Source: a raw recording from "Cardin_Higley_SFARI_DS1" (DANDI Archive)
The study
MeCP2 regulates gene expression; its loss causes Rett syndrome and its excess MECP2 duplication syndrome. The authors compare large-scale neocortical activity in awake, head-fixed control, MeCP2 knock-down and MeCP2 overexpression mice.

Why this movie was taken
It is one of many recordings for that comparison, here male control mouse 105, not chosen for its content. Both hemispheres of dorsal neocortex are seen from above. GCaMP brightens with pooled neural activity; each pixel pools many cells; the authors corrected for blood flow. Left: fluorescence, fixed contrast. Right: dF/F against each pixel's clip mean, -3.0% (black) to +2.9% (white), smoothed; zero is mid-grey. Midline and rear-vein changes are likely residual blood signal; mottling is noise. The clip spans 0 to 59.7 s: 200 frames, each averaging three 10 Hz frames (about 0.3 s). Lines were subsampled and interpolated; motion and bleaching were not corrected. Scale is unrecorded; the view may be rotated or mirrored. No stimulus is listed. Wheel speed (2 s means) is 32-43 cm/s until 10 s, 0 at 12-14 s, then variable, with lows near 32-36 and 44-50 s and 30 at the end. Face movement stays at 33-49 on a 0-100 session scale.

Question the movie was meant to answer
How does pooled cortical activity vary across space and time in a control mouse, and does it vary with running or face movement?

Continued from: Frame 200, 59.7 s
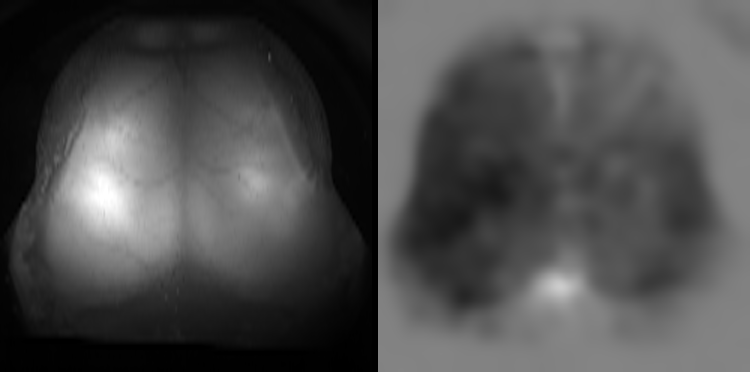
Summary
The two hemispheres of this control mouse's dorsal neocortex work as one coupled network (their mean signals correlate at 0.92). Thalamic input, callosal connections and neuromodulators normally coordinate local populations, and GCaMP reports their pooled calcium. Throughout the minute, activity alternated between broad two-sided rises and lows of about 2%, often reversing within 1-3 s. The cortex was near or below average during fast running at 0.0 s, rose at 13.2 s with the wheel still, and peaked strongly at 15.6 s and, highest of all, at 21.3-21.6 s, when posterior areas stayed raised longest. Deep shared lows came at 38.1-39.0, 47.1 (the deepest), 50.7 and 59.7 s. Local departures rode on these swings: lateral, probably somatosensory, cortex led on one side at 15.0 and 33.0-33.3 s, and paired sensorimotor sites dipped through 46.8-47.1 s and peaked by 47.7 s. The large veins also changed, sometimes within 0.3 s, probably through filling and emptying. They probably inflated some cortical changes but opposed or missed others, so a substantial neural share is likely. Brain movement and focus changes were too small to explain the local patches.

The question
The movie answers partly. Pooled activity varies mainly as broad two-sided swings, with smaller regional and one-sided differences (15.0, 21.0-21.9, 25.8, 33.0, 47.7 and 59.7 s). It shows no clear dependence on running: over 2 s averages cortical activity and wheel speed correlate only weakly (r = 0.28, no better than many time-shifted matches), the deepest low came with the wheel still, and another low came at 30 cm/s. Frontal areas followed speed somewhat more (r = 0.46), but much of this was shared slow drift. The rear sinus, by contrast, followed wheel speed closely (r = 0.79), so running-linked signal here is largely vascular. The mouse also rarely rested: in a mostly resting recording from this mouse, and in one from another control, cortex and rear sinus both rose with running bouts. The rises at 15.0 and 48.9 s, as the sinus cleared after stillness, may be weaker versions. Sensorimotor signal rose slightly with face movement (r = 0.47), but the face range was narrow and the link weakened once venous signal was removed. Residual blood signal limits confidence, and one control mouse cannot show any MeCP2 effect.

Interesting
1. Activity rose laterally first at 20.7 s and lingered in posterior cortex at 21.9 s; at 48.9-49.5 s it also extended into posterior cortex, less clearly. This could be a travelling wave or sequential recruitment under arousal. Confidence is low, with one good example. Test with full-rate, blood-corrected lag maps over the session, alongside pupil size.

2. Paired sensorimotor sites repeatedly dipped and peaked together (39.3-39.6, 46.8-47.1, 47.7 and 49.2 s). Callosal or thalamic coupling, or limb and whisker movement, could link them; both lie where GCaMP is bright, which may exaggerate them. Confidence is moderate that the pairing is real tissue signal, low for its cause. Test with a calcium-independent reference channel and paw and whisker video, then silence one side.

3. The rear sinus is brighter during running and dark when the mouse stops (11.1-14.7 and 45.0-48.6 s), and can reverse within 0.3 s. Locomotion raises intracranial pressure (PMC7556878), which could squeeze thin-walled sinuses, and even calcium-insensitive GFP brightens by about 1% at running onset in mouse visual cortex (PMC12119086). Overcorrection for blood could also set the sign. Confidence is high for the link to running, low for the mechanism. Test with reflectance imaging, intracranial pressure and respiration, also asking whether the probable olfactory bulb dips at 49.2 and 53.4-54.0 s follow breathing.

